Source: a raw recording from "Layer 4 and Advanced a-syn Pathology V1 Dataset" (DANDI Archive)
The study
Alpha-synuclein preformed fibrils, which seed Lewy-like aggregates, were injected into mouse primary visual cortex (V1). Neuronal calcium was then imaged in vivo to follow layer 4 activity at 3-6 months and, in a different mouse line, activity at an advanced stage of pathology.

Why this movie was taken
It is one of many runs in that collection and was not chosen for its content. It shows live Scnn1a-Cre:GCaMP8s mouse 1302, 3 months after injection; the file does not say whether fibrils or a control were given. The run is labelled DG, read as drifting gratings; stimulus times are not stored. Two-photon imaging of GCaMP8s, mainly in layer 4 excitatory neurons: brighter when they fire, does not label aggregates. Left: fluorescence, fixed contrast. Right: dF/F in the same field against each pixel's 30th percentile in the clip, 0% black to +150% white; speckle is noise, embossed edges are tissue motion. Raw frames 670-1269 of 1500 (10 Hz), 4 averaged per frame: 150 frames, 0.4 s apart, 0-59.6 s on the clip's clock. Rigidly aligned, smoothed, bleaching uncorrected. Scale not recorded; orientation may be rotated or mirrored.

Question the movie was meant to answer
Which cells in the field change in fluorescence during a visual stimulation run, when, and how are changes distributed across cells and time?

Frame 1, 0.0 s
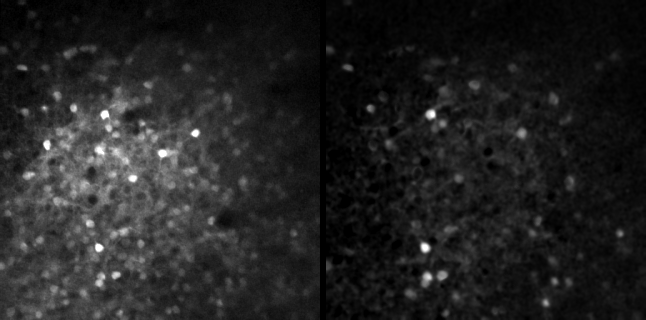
This is mouse V1, where Scnn1a-Cre directs GCaMP8s mainly to layer 4 excitatory neurons. These cells receive visual input from the thalamus, combine it with local recurrent excitation and inhibition, and pass it to other layers. When a neuron spikes, calcium enters through voltage-gated channels and GCaMP8s brightens, then fades as calcium is cleared. In mouse V1 generally, gratings drive only those neurons whose orientation, direction and receptive-field preferences match, so sparse, changing groups are expected. Fibril-seeded aggregates could alter that excitability, but this animal's treatment is unknown and aggregates are not labelled.

The clip opens mid-run, with the network already sparsely active. Labelled somata sit in dense, fluorescent neuropil, yet only a few are strongly above their own baseline: one in the upper part of the dense patch, one below it, and a close pair farther down. Dimmer neurons may be firing less or still decaying from earlier spikes. Brightness alone is not activity: one of the brightest somata is black in dF/F, so it is at or below its reference level, with high resting signal from strong expression or raised calcium. The neuropil is only weakly elevated, arguing against strong population-wide synchrony now. Whether a grating is showing cannot be told.

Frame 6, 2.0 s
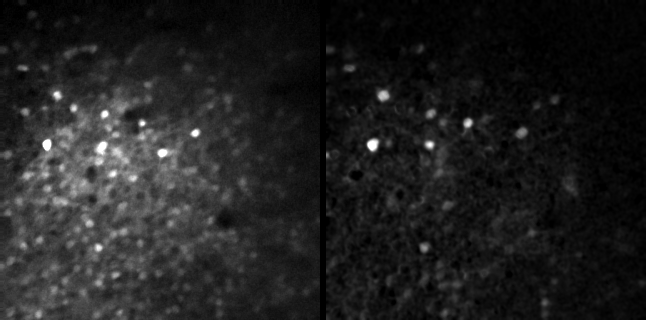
The active set is being replaced: neurons that were firing at the start are falling quiet while others are recruited one after another. The upper neuron and the one far below it fade over 1-2 s, and the close pair is nearly back to baseline. In other preparations GCaMP8s decays in a few hundred milliseconds after one spike, so these slow declines probably reflect tapering firing or clearance of a large calcium load.

Meanwhile, a neuron at the edge of the dense patch switches on by 0.4 s and stays saturated, which suggests sustained spiking. One beside the dark, vessel-like gap climbs to a peak near 1.6 s, when an attached process also brightens, probably a dendrite carrying calcium from back-propagating spikes. Two more rise from about 1.2 s. Active and silent cells are intermixed. The neuropil swells slightly at 0.4–0.8 s and then eases, with tissue movement around 0.8 s. A new grating could recruit a differently tuned group, but the staggered onsets fit spontaneous or behaviour-related firing equally well.

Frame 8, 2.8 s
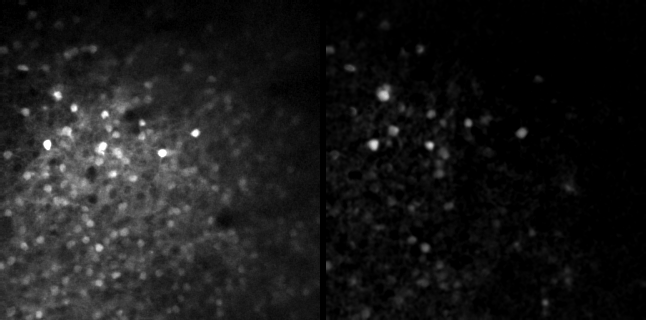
The active set keeps turning over, but the tissue also seems to move, so not every change here can be read as spiking. The neuron beside the vessel-like gap fades from its peak and its process is no longer distinct by 2.8 s, consistent with firing tapering and calcium being cleared. The neuron at the patch edge dims slightly but stays among the strongest, and its neighbour toward the patch centre stays elevated, so some cells are still holding calcium well above baseline.

Just above and beside that edge neuron, another soma goes from near baseline to faint at 2.4 s and clear at 2.8 s. A small cluster below the central neuron also strengthens modestly. Meanwhile the diffuse neuropil signal drops across the field. This could mean less shared synaptic and axonal input, but edge artefacts at 2.4 s and crisper somata at 2.8 s suggest a slight shift in depth. That shift, perhaps from animal movement, could account for some newly visible cells.

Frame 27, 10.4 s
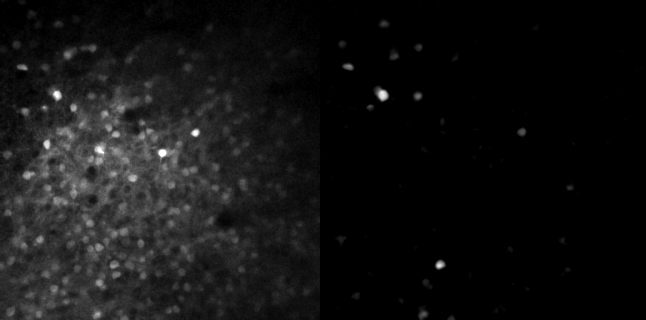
Activity has narrowed from many scattered neurons to a few persistent ones. The strong neuron above the dense patch stays at or near saturation from 4.0 to 10.0 s and dims slightly by 10.4 s. GCaMP8s clears much faster than that, so it is probably still spiking, although saturation hides its peaks. A flattened soma near the field's edge instead flares by 4.0 s, holds to 5.6 s, drops to a weaker plateau and swells again near 9.6 s, as if an initial burst gave way to slower firing. A lower neuron fires in at least three bouts, peaking near 4.4 s, 6.8 s and 8.4–10.0 s with deep troughs between.

Most patch neurons that were active at 2.8 s fade unevenly and are at or below reference by 9.2 s, though one at the patch's far edge stays moderately elevated to 10.4 s. At 5.2 s the whole field, cell-poor margins included, brightens by 6–11% for one frame, then neuropil falls almost everywhere. Changing axonal and dendritic input could do this, but so could a change in focus or light level. Unequal timing across cells argues against motion alone, and no common stimulus-locked onset is evident.

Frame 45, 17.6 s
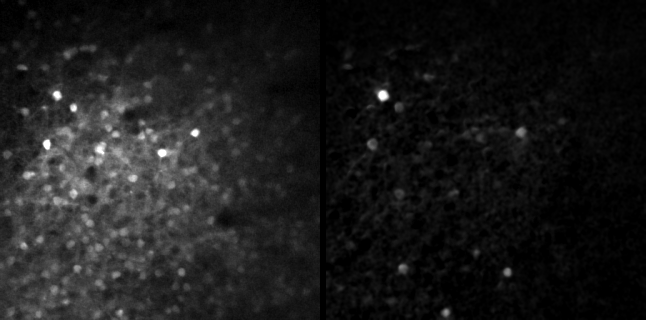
Activity is passing between nearby neurons in the lower field rather than engaging them together. The lower neuron that was strong at 10.4 s fades by 11.6 s as a neighbour switches on. That neighbour peaks near 13.2 s, falls to about half by 14.4 s and lingers to about 15.6 s, while a third, only faint at 14.0 s, brightens to a peak near 16.4 s and is still active at 17.6 s. Such relays could reflect changing visual drive or ongoing cortical activity.

The persistent upper neuron dims, recovers at 14.0 s, dims again and saturates by 17.2 s, suggesting repeated bouts rather than steady firing. A cell just below it brightens as a ring at 16.4 s, as expected for cytosolic GCaMP largely excluded from the nucleus.

Neuropil in the dense patch rises modestly at 12.8–14.0 s alongside several somata, perhaps from shared local input. The fine mesh at 17.6 s extends nearly field-wide, so movement or a focus change could contribute; it is not clear evidence of synchronous firing.

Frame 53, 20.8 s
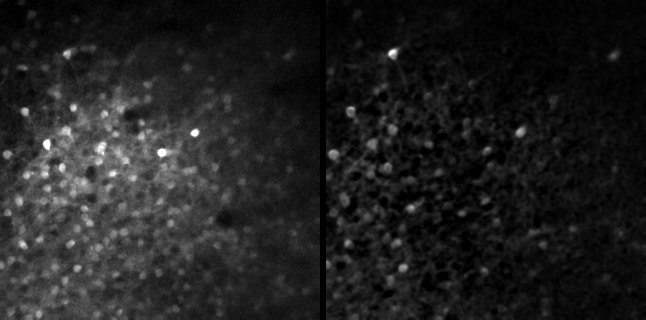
The population appears to change abruptly, but the tissue has probably moved in depth, bringing partly different neurons into the imaging plane. Before that shift, one lower neuron flares to saturation at 18.4–18.8 s while another lower neuron fades, which fits the sparse, cell-specific firing seen earlier. The persistent upper neuron dims from 18.8 s.

At 19.6 s the field blurs. A mesh of dark, soma-sized holes and new bright somata then appears together across the dense patch and remains as the image sharpens by 20.8 s. Several previously visible somata, including the upper neuron, are lost or nearly lost even in raw fluorescence. Their disappearance therefore cannot be read as silence, nor can the newcomers be read as a synchronous burst. Animal movement is a likely cause, and arousal could also change firing.

Near the top, a soma with a fine process brightens by 20.4 s and strengthens at 20.8 s, perhaps from spiking with dendritic calcium, though continued refocusing could contribute.

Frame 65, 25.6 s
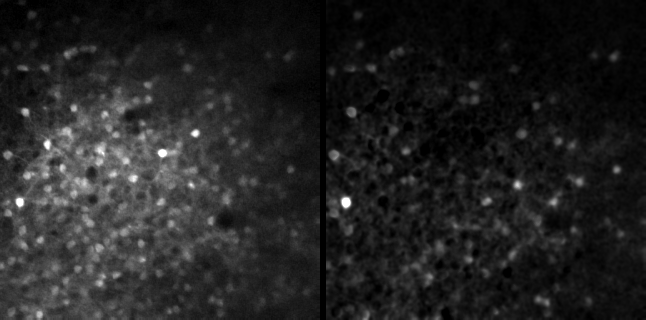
Sparse firing again stands out from the movement artefact, led by one neuron at the left edge of the field. It is already clearly above baseline at 21.6 s, saturates by 22.4 s and remains so to 25.6 s, longer than one spike's GCaMP8s transient, so it is probably firing repeatedly. Its straight process, probably a dendrite, is visible at 22.4–23.2 s, weak at 24.0 s, clear at 24.8 s and largely lost by 25.6 s. Renewed bursts sending calcium into the dendrite could explain this, although small focus changes could too.

Other cells are briefer. The top neuron fades by 21.6 s while its soma stays visible, which favours a real calcium transient over refocusing alone. A patch neuron flashes at 23.2 s and is nearly gone by 24.0 s. Several scattered neurons beyond the patch brighten between 21.2 and 23.6 s, possibly through shared input, then decline unevenly. The mesh softens from 24.0 s, suggesting steadier tissue. Neuropil swells briefly at 21.2 s, before most of these peaks, and rises again by 25.6 s, so the sustained firing does not simply follow it.

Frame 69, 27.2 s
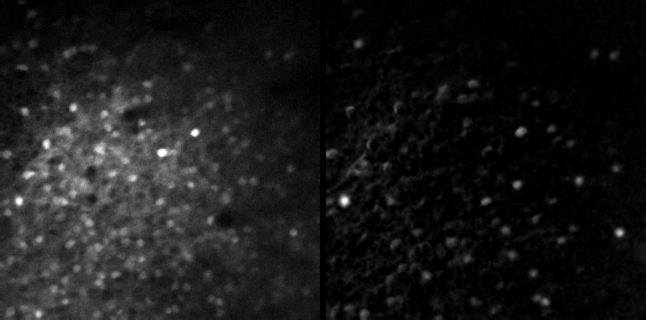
Tissue movement again mixes with sparse firing, so the steadier period noted at 24.0 s was brief. The clearest recruit is an isolated neuron beyond the patch, on the opposite side from the left-edge neuron. It flared near 22.0 s, is faint again at 26.0 s, climbs through 26.4 and 26.8 s and stays bright at 27.2 s. This stepwise second rise, with other cells nearby staying dim, fits accumulating calcium from repeated spikes better than a uniform shift would.

The left-edge neuron is saturated through 26.4 s and then shrinks and dims slightly, but remains strongly elevated. It may be firing less, although it could also be leaving focus. Two somata above it lose most of their signal from 26.4 s, just as the field smears and embossed edges appear. Several others that had appeared together at 19.6 s disappear with them, so the tissue is probably starting to return toward its earlier depth, and this joint loss is not silence.

Neuropil drops broadly by 27.2 s while several scattered somata stay bright. Reduced shared input is possible, but the accompanying movement makes a depth change at least as likely.

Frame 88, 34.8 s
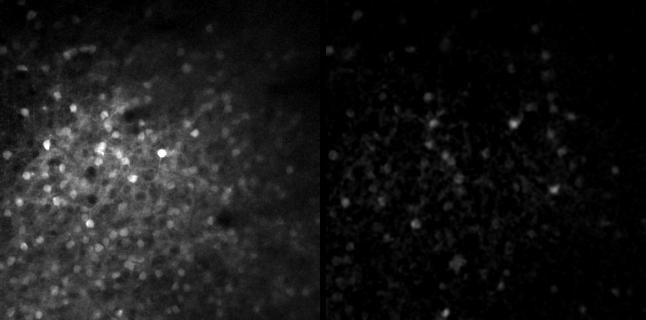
The network passes through a brief local co-activation, a quiet spell and then partial recovery. One patch neuron flares by 27.6 s and another, well below it, by 28.0 s, as neuropil swells through the upper and middle patch but little beyond it. Neuropil collapses by 28.4 s while both somata stay bright. Shared thalamic or recurrent input is a plausible cause, though movement just before it could contribute. The upper of the two holds to 29.6 s as the lower fades, and the left-edge and isolated neurons dim well below their earlier peaks.

From 28.8 s the persistent upper neuron of the first seconds gradually reappears just above the fading upper cell and holds to about 34.0 s; it returns as the tissue regains its earlier appearance, so refocusing and firing are mixed. At 31.2 s most somata are at or below reference. Fluorescence has dropped by about a fifth almost everywhere, cell-poor margins included, so weaker shared drive is possible but a change in light delivery, absorption or depth is not excluded. A bottom-edge neuron brightens by 32.4 s and peaks near 33.6 s. Neuropil recovers at 34.0–34.4 s, and by 34.8 s scattered patch somata emerge, some perhaps revealed by refocusing.

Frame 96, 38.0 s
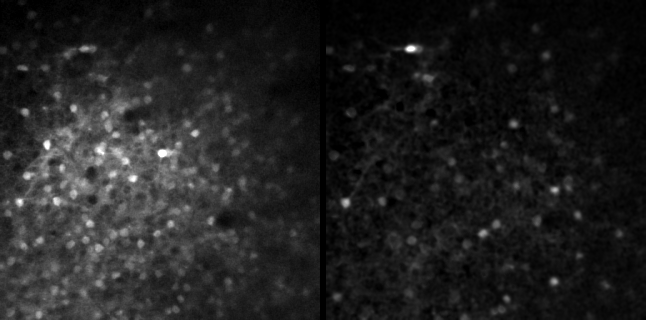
Layer 4 activity keeps moving from cell to cell, with some neurons firing briefly while others hold their calcium high. Two neurons on the patch's far side, both first distinct at 34.8 s, stay well elevated to about 37.6 s; because they appeared together even in raw fluorescence, refocusing probably helped reveal them. The lower-left patch neuron that was bright at 34.8 s fades by 36.0 s as one just above it switches on, holds to 36.8 s and declines. A central patch neuron peaks around 36.4–36.8 s, and farther down two close neighbours brighten gradually, the upper one first. Such staggered peaks argue against one common drive, though two adjacent cells rising together could share input.

The sharpest recruit is a flattened soma near the top, quiet at 36.8 s but saturated at 37.6 and 38.0 s. That jump suggests a rapid burst, and the thin extension beside it may be a dendrite filling with calcium. At 38.0 s the left-edge neuron brightens again with its long, straight process, again consistent with dendritic calcium during spiking.

Neuropil also rises broadly at 38.0 s, possibly from shared input, but the softer raw image makes a focus shift equally plausible.

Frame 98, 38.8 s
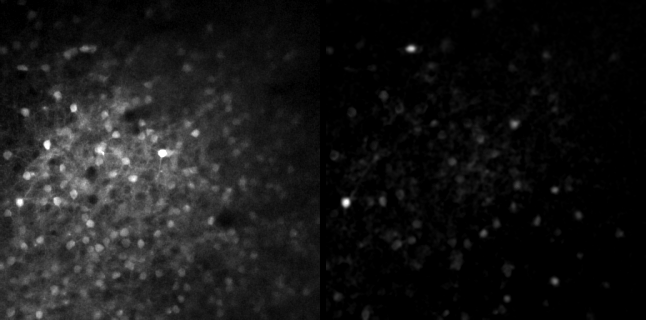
The left-edge neuron fires harder as most of its neighbours wind down. Its soma climbs from bright at 38.0 s to saturated at 38.4 s and dims only slightly by 38.8 s, so repeated spiking is likely. Its long process is clearest at 38.4 s and faint by 38.8 s while the soma largely holds. Thin dendrites generally clear calcium faster than somata, so dendritic calcium may be falling first, although a small depth shift could also hide the process.

The flattened top neuron stays strongly elevated but shrinks slightly by 38.8 s, and the close pair lower down fades in steps, consistent with tapering firing.

Neuropil falls modestly at 38.4 s, then sharply by 38.8 s, lingering weakly in the central patch and nearly vanishing below and beyond it. Shared input could be ebbing, but raw somata sharpen as the haze drops, making refocusing a likely contributor. The faint, irregular lower somata that emerge at 38.8 s are therefore weak evidence of new firing.

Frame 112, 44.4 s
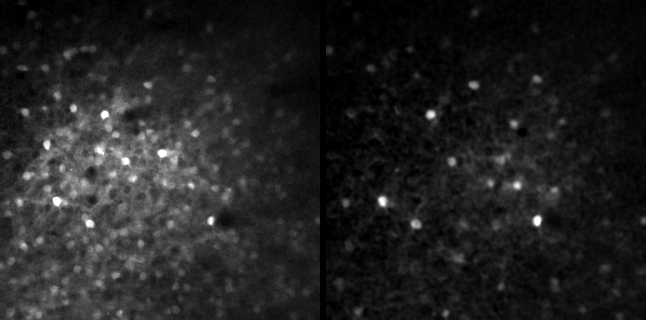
Firing passes to a new set of neurons, then broadens into a partly shared local co-activation. The left-edge neuron loses about 40% by 39.6 s, holds that level to 40.4 s and fades by 43 s; the flattened top neuron declines steadily over the same seconds. Both fall more slowly than GCaMP8s clears, so firing probably tapers. A lower-left patch neuron switches on at 40.8 s, saturates by 41.2 s, sinks by 43.6 s and rebounds at 44.4 s, which suggests two firing bouts.

The upper-patch neuron that was active when the clip opened, beside the upper vessel-like gap, switches on again by 42.0 s and saturates by 43.6 s with a fine process, probably a dendrite. A neuron beside the lower gap climbs from faint at 42.4 s to saturated at 43.6 s, so it probably began bursting.

From about 43.2 s neuropil rises around one far-side neuron as it brightens, and by 44.4 s several of its neighbours and two deeper cells join. Common thalamic or recurrent input is plausible. Tissue movement at 40.8 s makes changes then unreliable, but raw somata remain distinct through these later onsets, favouring real activity.

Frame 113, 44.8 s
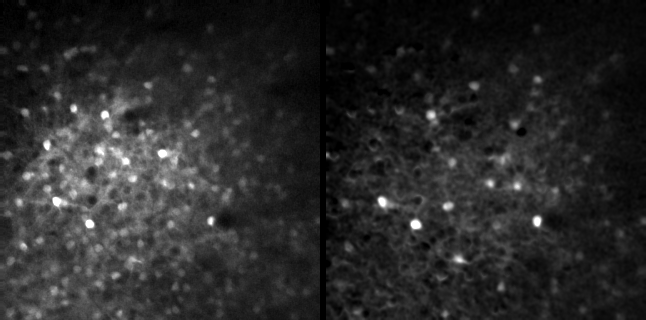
Neuropil rises across most of the dense patch to its highest level so far as a few neurons fire harder, but tissue movement probably accounts for part of the change. In the lower-left patch, one soma stays saturated while its lower neighbour climbs from moderate to saturated, suggesting stronger spiking. A soma to their right, barely above baseline at 44.4 s, is now bright, and farther down a tapered soma strengthens along with the start of a process, probably a proximal dendrite.

Other cells hold steady or ease slightly, including the neuron beside the upper gap, so this is not a uniform gain in activity. Shared synaptic and axonal input could raise neuropil around quiet somata, but the mesh of soma-sized dark holes and embossed left-side edges resemble the 19.6 s shift. The new soma also appears only now in raw fluorescence, so refocusing may have revealed it. The lower-left neighbour, distinct in both frames, is the stronger case for real firing.

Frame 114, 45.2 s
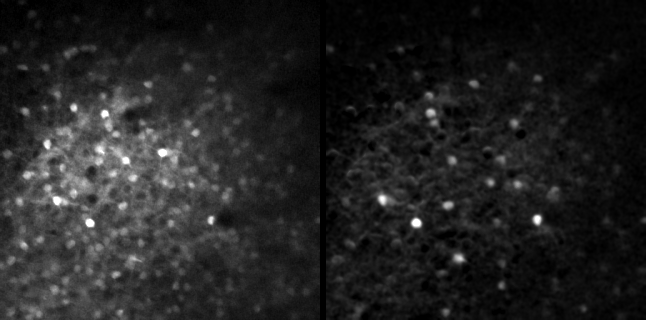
The shared neuropil rise subsides by about a third within 0.4 s, while the neurons that were firing hardest hold their calcium. Diffuse signal drops across the dense patch and beyond it but stays well above its earlier level, yet the lower of the two lower-left patch neurons and the neuron beside the lower gap stay saturated, and the upper lower-left neuron dims only slightly. These cells are probably still spiking as common axonal and dendritic input ebbs. GCaMP8s is fast enough for such a fall, but somata have shifted slightly and dark, soma-sized holes remain, so returning tissue position may explain much of it.

Moderately active cells weaken more: two neighbours on the patch's far side dim together by about a third, consistent with tapering firing or loss of overlying haze. The tapered lower soma stays bright while its process shortens, perhaps from dendritic clearance or defocus. The soma that appeared at 44.8 s persists despite the neuropil drop, which modestly favours real activity, although a lasting focus change is not excluded.

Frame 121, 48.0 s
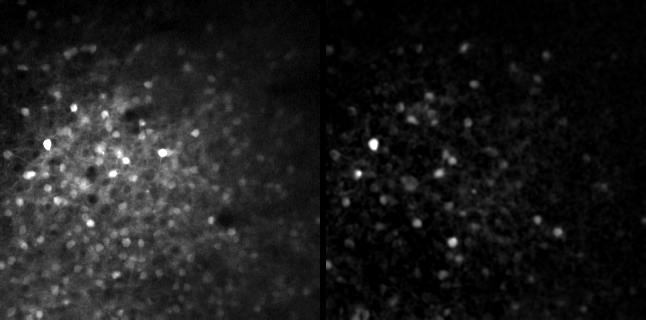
Firing reaches its widest spread so far and then hands over from the lower-patch group to neurons on the patch's left flank. Near 46.0 s about a tenth of the detectable somata are strongly elevated together. The lower-left pair and the neuron beside the lower gap then decline over 1-3 s, and the tapered soma loses its process and then most of its signal. Their spread-out decays suggest each cell's firing tapers separately. The soma that appeared at 44.8 s also fades by 46.4 s, as a calcium transient would.

The upper left-flank neuron, the patch-edge cell that fired in the first seconds, is distinct in raw fluorescence but weak at 45.6 s; it brightens at 46.0 s and is saturated by 47.2 s, so it probably keeps spiking through 48.0 s. Its lower neighbour follows, jumping between 47.2 and 48.0 s. A soma just above the tapered one rises from 45.6 s, dips near 47.2 s and recovers, suggesting two bouts. A central neuron also strengthens; a thin line running from it at 47.6 s may be a dendrite, but it is gone by 48.0 s.

Neuropil rebounds at 46.0 s as the flank neuron rises, so shared input may contribute there, then ebbs to its lowest at 48.0 s while the later onsets proceed. Edge artefacts at 45.6 s make the earliest changes less certain.

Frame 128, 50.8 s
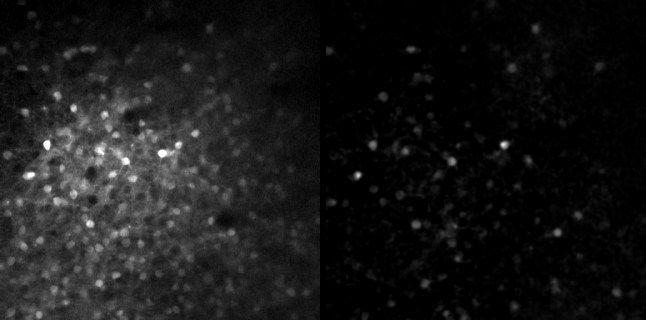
The left-flank neurons wind down at different rates, and firing passes to new cells on the opposite side of the patch. The upper flank neuron stays saturated to 49.2 s, then fades to a weak signal by 50.8 s. Its lower neighbour barely declines until 50.0 s, so it probably keeps spiking longer. Just across the lower gap from the neuron that burst at 43.6–46.0 s, a different cell saturates by 48.8 s, holds to 49.6 s and then dims, while the earlier one goes on fading. Two cells flanking the same vessel therefore fire bouts seconds apart.

Among the central neurons, one fades steadily while its close neighbour, weak at 49.6–50.0 s, recovers by 50.4 s, again favouring separate timing over shared drive. The far-side recruit is absent at 50.0 s, appears at 50.4 s and is bright at 50.8 s, probably a burst onset, though its soma also emerges only then in raw fluorescence.

Neuropil falls to a low level by 50.8 s. Streaked edges at 49.6–50.4 s show tissue movement, so reduced shared input and refocusing cannot be separated, nor can scattered somata emerging beyond the patch be called new firing.

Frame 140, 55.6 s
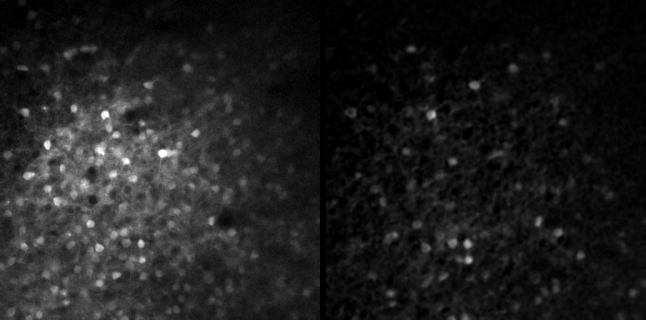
Two adjacent neurons in the lower patch burst almost together, a contrast with the mostly staggered firing before. Both are near baseline at 52.4 s and saturated by 53.2 s while surrounding somata stay steady, so refocusing is an unlikely cause. A thin process bridges them and another rises from the upper soma at 53.2 s, probably dendrites carrying spike-related calcium. Shared input or mutual excitation could explain the joint onset, though the smaller lower body might belong to the same cell. The upper soma dims first, by 54.8 s, and both are weaker but still elevated at 55.6 s, consistent with tapering firing.

A neighbour just beside them is active at 51.6–52.4 s and fades as they ignite. The central neuron peaks near 52.4 s and declines gradually, while the left-flank neuron goes quiet.

At 55.6 s a mesh of dark, soma-sized holes and broad neuropil returns, suggesting another depth shift. The neuron beside the upper gap brightens strongly then, probably with renewed firing, but refocusing may contribute.

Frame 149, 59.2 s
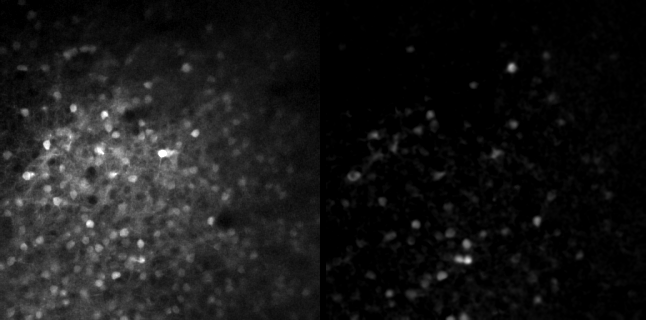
Firing passes from neurons beside the vessel-like gaps to cells near the top and in the lower patch. The neuron beside the upper gap saturates at 56.0–57.2 s, then declines stepwise. The one beside the lower gap climbs more slowly, peaks at 56.8 s and fades later, so each probably fires its own bout. The 56.0 s peaks overlap with embossed movement edges, but both somata are distinct in raw fluorescence and outlast them, favouring real spiking.

A neuron just above and beside the lower pair peaks at 57.2 s and a lower-left neuron rises from 57.6 s, while the top neuron strengthens to 59.2 s, though it is barely visible in raw fluorescence at 56.8 s, so refocusing may help.

In the lower pair, the upper soma re-brightens at 56.0–56.8 s while the lower body fades. The tapered soma beside that lower body then rises from 57.6 s and peaks near 58.8 s, and by 59.2 s the lower body flares past it while the upper stays moderate. This makes my suggestion that both belong to one cell less likely.

Neuropil falls after 56.0 s, recovers partly at 57.2–57.6 s and is nearly at reference by 59.2 s, through changing shared input or refocusing.

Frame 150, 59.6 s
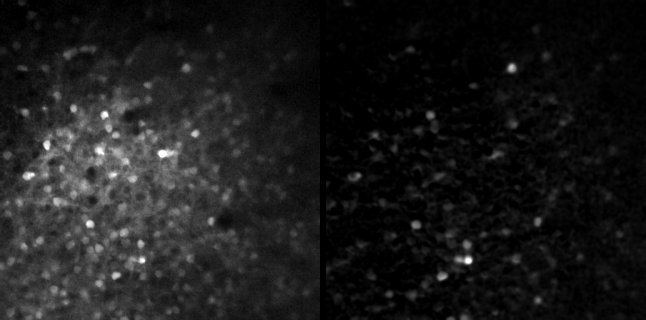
The clip ends as it began, with sparse firing and no sign of a shared onset. In the lower patch, the lower body brightens from strong to saturated while the neighbour beside it barely changes and the upper soma just above stays moderate and weakens slightly. A rise in one cell but not in those touching it favours separate firing, with the lower body probably still spiking, although saturation hides how large the rise is. The top neuron strengthens slightly, and the neuron beside the lower gap holds a modest level.

Streaked edges appear across the patch. Tissue movement is therefore the likelier cause of small losses of contrast among weaker somata than a common drop in firing.

Across the minute, activity has passed between small, intermixed groups. Without stimulus times, visual drive cannot be separated from ongoing or behaviour-related activity, and nothing here shows an effect of fibrils.

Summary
Layer 4 excitatory neurons in V1 integrate thalamic and local recurrent input. Spiking admits calcium, which brightens GCaMP8s. Over this minute, firing was sparse and passed between small, intermixed groups. Some neurons flashed briefly, while others held high calcium for seconds, as in the upper neuron at 4.0–10.0 s. Neighbours in the lower field took turns at 10.4–17.6 s. Local co-activations with raised neuropil appeared near 28.0 s and, most widely, at 44.4–46.0 s. A field-wide lull came at 31.2 s, but it dimmed cell-poor margins as much as the patch, so reduced firing is not its only possible cause. The upper left-flank neuron, active in the first seconds, was saturated again at 47.2–49.2 s, and two adjacent lower-patch neurons ignited almost together by 53.2 s, then diverged by 59.2–59.6 s. Several somata brightened along with thin processes, probably dendrites carrying spike-related calcium (left-edge neuron, 22.4 and 38.0 s). Tissue movement recurred, most clearly from 19.6 s, when somata appeared and vanished even in raw fluorescence, with a partial return after about 26.8 s, so changes there and in other embossed frames are unreliable.

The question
Partly answered. The movie shows which neurons change and when: of about 157 detectable somata, typically three are more than 75% above reference at any moment, rising to about 16 at 46.0 s, and membership turns over within seconds (compare 0.0, 38.0, 48.0 and 59.6 s). Active cells are scattered among quiet ones, mostly with staggered onsets; 28.0, 44.4–46.0 and 53.2 s show local co-activation, but no convincing field-wide burst. The strongest cases are somata distinct in raw fluorescence before they brighten, such as the left-flank neuron at 46.0–49.2 s. Depth shifts limit the map, notably at 20.8 s. Without stimulus times, visual responses, tuning and spontaneous or behaviour-related activity cannot be separated; a spontaneous-activity run from another mouse in this collection also shows sparse, scattered firing with plateaus of several seconds, so neither feature marks a visual response. No fibril effect can be judged.

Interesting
First, some neurons hold calcium high for seconds (4.0–10.0 s; 22.4–26.8 s). This could reflect sustained drive, high excitability or slow calcium clearance. I am fairly sure of the plateaus, but not of their cause. In a striatal fibril-seeding model, cortical transients were larger but decayed normally (PMC8643497), which would make slow clearance the weaker link to fibrils. Stimulus-aligned trials and targeted electrical recording would separate these, and known treatment groups would test for a fibril link.

Second, the adjacent lower-patch neurons brightened together by 53.2 s but behaved differently by 59.6 s. They may share an input that only sometimes dominates. Confidence is moderate, because one joint event could be chance. Repeated trials, pairwise correlations with neuropil removed, and paired recordings would test this.

Third, one soma stays among the brightest in raw fluorescence throughout, yet never rises more than about a third above its own reference. It may express much indicator, hold high resting calcium or fire so steadily that its reference is already raised. Its brightness is clear; the cause is a guess. A calcium-independent marker, fluorescence-lifetime calcium imaging and high-resolution checks for a filled nucleus would help.

